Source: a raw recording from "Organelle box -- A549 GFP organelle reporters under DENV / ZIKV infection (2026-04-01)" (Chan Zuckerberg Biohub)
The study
Live A549 human lung adenocarcinoma cells, each well carrying one GFP-tagged organelle marker (SEC61B, TOMM20, EEA1 or CLTA), were imaged in 3D on a spinning-disk confocal, uninfected or after adding Dengue or Zika virus. The collection pairs organelle reporters with label-free phase; its machine-predicted channels are not shown here.

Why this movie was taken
It is one of 17 Zika fields with this marker (wells A5, A6), and comes from well A6; uninfected and Dengue fields serve for comparison. It was not chosen for its content and may be uneventful. Left: GFP-SEC61B, marking endoplasmic reticulum, as a maximum projection that may not span the full cell depth, shown with gamma 0.7; the brightest parts can saturate. Right: the same field in phase, one plane, reconstructed from brightfield. Scale 0.352 µm per pixel. Four frames, at 0, 6, 12 and 18 h after the first; filming began a few hours after virus was added (exact delay and dose not given). No channel reports which cells are infected. Cells can move, divide or detach unseen between frames. Bleaching, drift and focus are not corrected.

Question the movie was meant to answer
Does the distribution or brightness of the ER marker, or the shape and number of the cells, change over 18 h in a Zika-exposed well, and in which cells?

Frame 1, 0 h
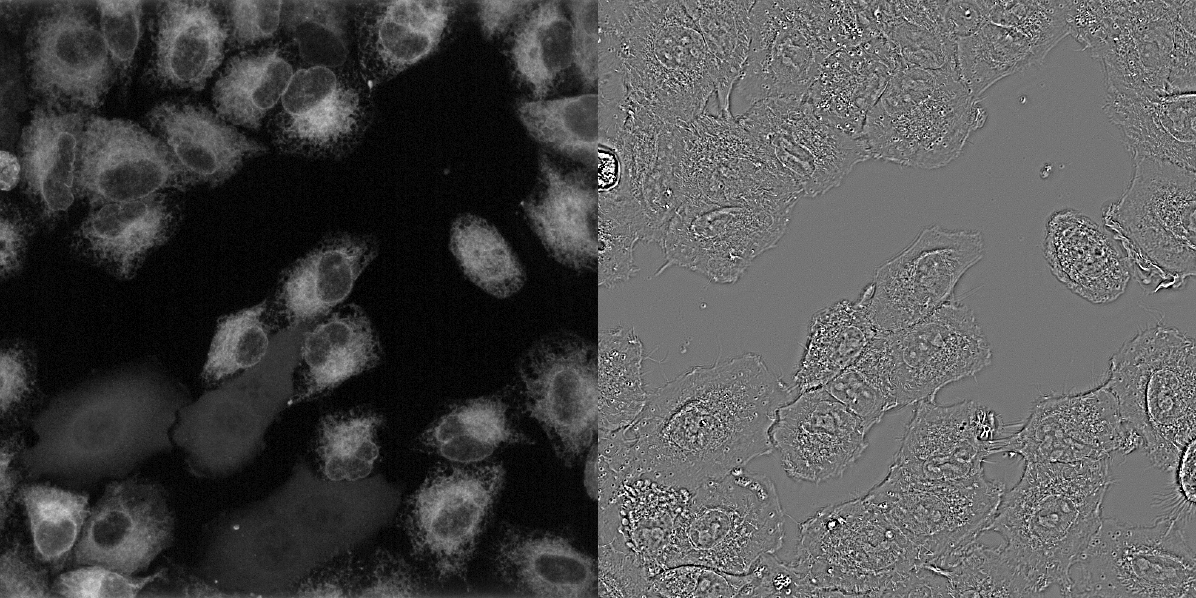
These A549 cells carry GFP on SEC61B, a tail-anchored subunit of the Sec61 channel through which ribosomes thread new proteins into or across the endoplasmic reticulum (ER). The ER is one continuous membrane, running from the nuclear envelope through dense perinuclear stacks to peripheral tubules. Zika depends on it: in other work, the viral polyprotein is made and inserted there, replication vesicles form as ER invaginations, and infected cells can gather ER beside the nucleus, vacuolate and die (PMC6971992, PMC10754076). The movie asks whether such remodelling appears here.

Most cells now have an intact ER, with a nuclear rim, a lacy periphery and often a denser mass on one side of the nucleus. That mass may simply reflect the thicker cell centre, and several nuclei are already notched or lobed; uninfected wells of this experiment show both, so neither identifies infection. Cells form flat, spread islands around open substrate. One isolated oval cell is compact, its ER signal covering the nucleus, perhaps because it is poorly attached or recently divided; a few others at the edges are rounded.

At least three spread cells, with about five nuclei between them, have weak, even fluorescence that fills the nucleus too, without a network. They probably lack properly ER-anchored GFP, through reporter loss or a cleaved, soluble tag. Similar cells occur in uninfected wells and these look healthy in phase, so viral ER destruction is an unlikely explanation.

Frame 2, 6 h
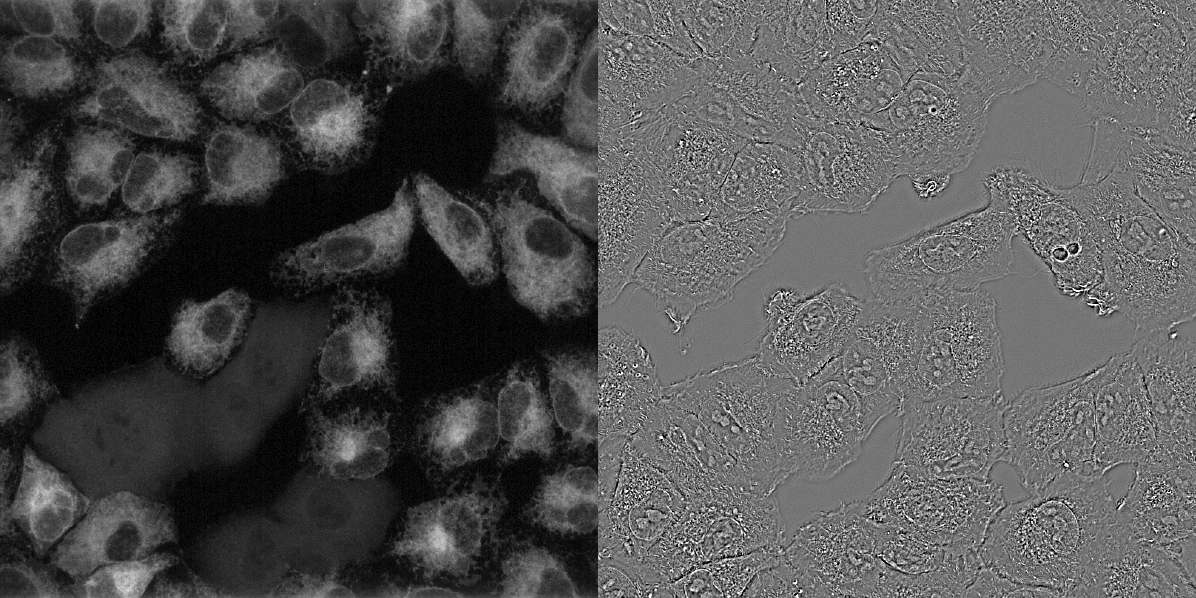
The culture is still spreading and migrating rather than dying: cells extend into the open substrate, which shrinks from roughly 27% to 15% of the field, with no widespread rounding or loss. The compact oval cell has probably flattened and joined its neighbours; the likeliest match is now tapered, with its nucleus clearly outlined by ER. That favours recovery from weak attachment or recent division over early death. Two round, refractile bodies lie over this cell in phase; its ER shows no matching holes, so adherent debris is more likely than vacuoles. The upper cell of the central trio probably moved into the gap and elongated.

Three cells in the lower centre and lower right now concentrate SEC61B in a compact mass beside the nucleus, with peak signal about a third to a half higher than at 0 h. Zika-infected A549 cells can cluster replication membranes on one side of the nucleus, at the microtubule-organising centre (PMC13288479), but ordinary crowding around the centrosome or a thicker cell centre could look similar, so these are only candidates to follow.

The weak, network-free cells remain intact in phase and spread over more area, which further supports a reporter difference over viral ER destruction.

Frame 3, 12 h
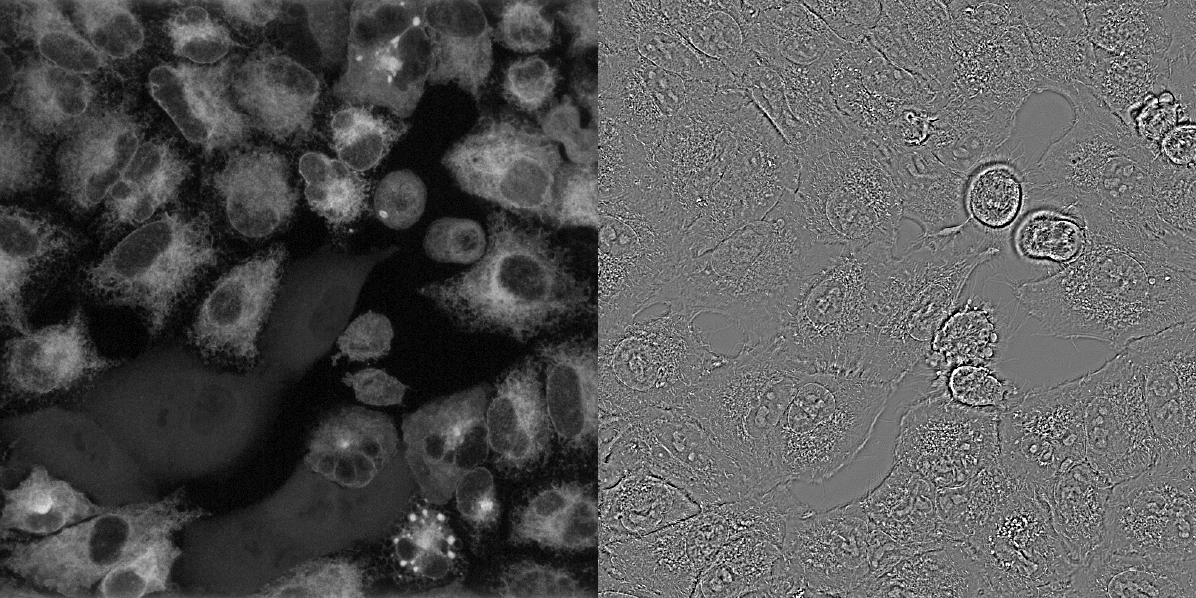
Between 6 and 12 h, a subset of cells breaks from the general pattern of spreading: all three cells that had compact SEC61B masses at 6 h now have abnormal ER. The lower-central one has several ER-rimmed dark compartments, likely nuclear lobes or micronuclei, clustered around a bright focus. Its neighbour also has a focus among dark compartments, and in both the lacy network has given way to diffuse signal. The third carries bright beads around dark spaces. A fourth cell, near the upper edge, gathers SEC61B into bright clumps over a diffuse background.

In other work, Zika first clusters ER at several sites before the clusters converge beside the nucleus (PMC10754076), so these four are the strongest infection candidates. The lobed nuclei alone are weak evidence, because uninfected wells of this experiment have them with a lacy ER; failed mitosis or vacuoles also remain possible without a DNA marker.

Several cells have rounded, including two in the gap, perhaps the tapered cells seen there earlier. Neither shows a clear nuclear rim of ER all round, which suits mitosis, though dying is possible. The ragged pair below are probably new sisters: they are small, lie side by side, and each seems to exclude ER from a bar-like centre.

Most neighbours keep a lacy ER, and the weak, network-free cells remain spread.

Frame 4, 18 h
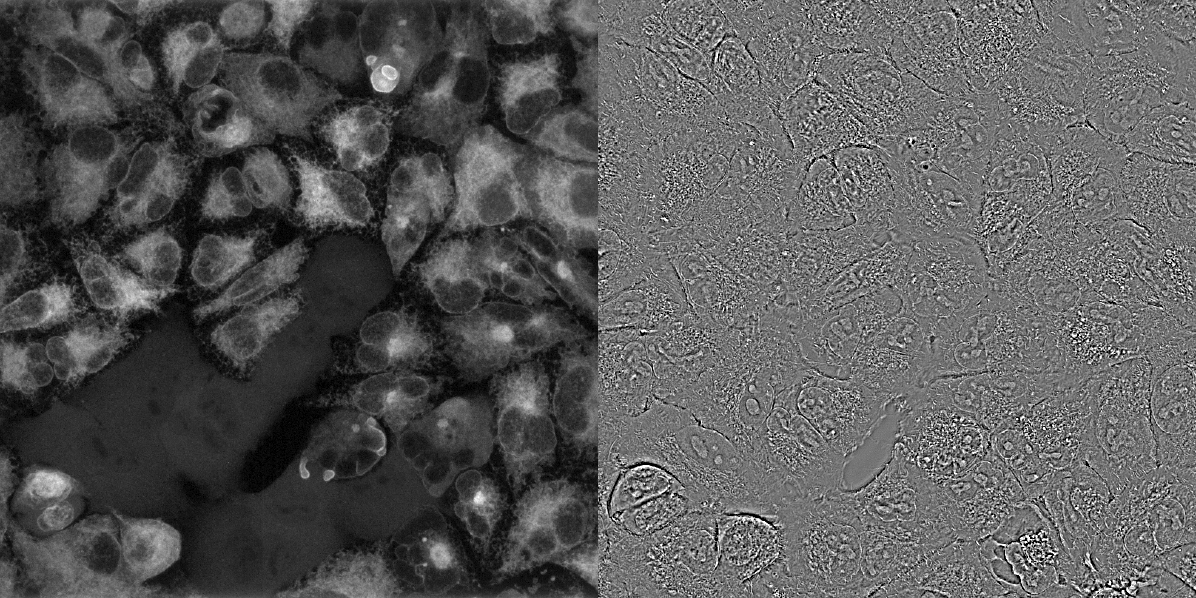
Between 12 and 18 h the monolayer nearly closes, leaving under 1% of the field open, while more cells, mainly beside the former gap and in the lower right, gather SEC61B into a tight focus against an indented or lobed nucleus. Compact bright accumulations rise from about 13 to 23 in the field, several of them sometimes in one cell; three uninfected fields have 6 or 7 by the same measure at this hour. In other work Zika concentrates ER into juxtanuclear replication centres (PMC10754076), so spreading infection is plausible. Nuclear lobing also occurs in uninfected wells, and nothing here marks infection.

The rounded cells in the gap are replaced by spread ones. Two cells with ER foci lie where the ragged pair was, so that pair was probably re-spreading, perhaps as daughters, rather than dying.

The strongest changes stay confined to a few cells. The many-compartment cell gains bright ER patches at its edge; its focus and its neighbour's dim, and both keep diffuse ER. The beaded cell probably now holds one main compact mass among dark compartments, as if its beads had merged, but it looks ragged and vacuolated in phase. The upper clumped cell has compact, sharply rimmed bodies, perhaps ER whorls, vacuoles or engulfed debris. At lower left, a rounded profile with bright inclusions is split in two in phase, so it may be a dying cell, a dividing pair or one cell engulfed by another.

Many cells keep a lacy ER, and the weak, network-free cells remain spread. There is no mass cell loss by 18 h.

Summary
The ER forms a continuous membrane around the nucleus and out to the cell edge. SEC61B marks this membrane, where, in other work, Zika makes its polyprotein and builds its replication vesicles. At 0 h, most A549 cells have a nuclear rim and lacy ER, in islands around open substrate; several nuclei are already lobed. By 6 h they spread into the gaps, and three cells in the lower centre and lower right gather SEC61B beside the nucleus. By 12 h all three have changed further: two hold dark, ER-rimmed compartments around a focus in otherwise diffuse ER, and one beads its ER. A fourth, near the upper edge, clumps it, and several cells round up, some probably to divide. By 18 h spread cells nearly close the monolayer, so rounding did not lead to widespread loss. More cells have a tight ER focus against an indented nucleus. A few look damaged, including a rounded profile at lower left and, at lower right, a ragged, vacuolated cell that is probably the beaded one. Many cells keep lacy ER throughout.

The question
The movie answers this partly. ER distribution changes in a subset of cells: perinuclear gathering appears at 6 h, clumps, beads and diffuse ER at 12 h, and more foci at 18 h, mainly near the former gap and lower right. Compact bright accumulations reach about 23 at 18 h, against 6 or 7 in three uninfected fields. Mean reporter signal over the cell-covered area rises by about a quarter, against changes within 7% either way in those fields; crowding and thicker cells may contribute. The weak cells' signal stays constant and almost nothing saturates, so bleaching or clipping is unlikely to distort this. Most cells remain spread while a few round or become ragged. Cover rises from about 72% to over 99%, through spreading plus probable division or immigration, and uninfected wells also fill in. Uninfected cells show lobed nuclei and network-free reporter cells, but not the bright foci with diffuse ER or the sharply rimmed bodies; a second field of this Zika well shows all of these. That favours an effect of exposure, but these are few wells, infection is unmarked, and a viral stain is needed to say which cells are infected.

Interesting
1. The many-compartment cell probably had a lobed nucleus at 0 h, since a notched one occupies the same place. As uninfected cells are often lobed too, lobing could precede ER gathering and reflect this cell line rather than viral pressure. Confidence is moderate for identity, low for cause. Frequent imaging with a DNA dye and later viral envelope staining would establish the order.

2. The weak, network-free cells stay spread and cover more area, from about 3,900 to 7,000 µm² by 18 h. They also occur in uninfected wells, so they are probably a heritable reporter variant making soluble GFP, rather than a product of infection. I am fairly confident that they are not dying. Sorting them, sequencing the reporter and staining endogenous ER would test this; staining virus would show whether they are equally infected.

3. The upper cell's ER clumps at 12 h give way to compact, rimmed bodies at 18 h, probably in the same cell, and similar bodies appear by 18 h in another field of this well. These could be ER whorls, ER-derived vacuoles, ER-phagy or engulfed debris; confidence is low. Correlative electron microscopy, with LC3 and LAMP1 labelling, could distinguish them.

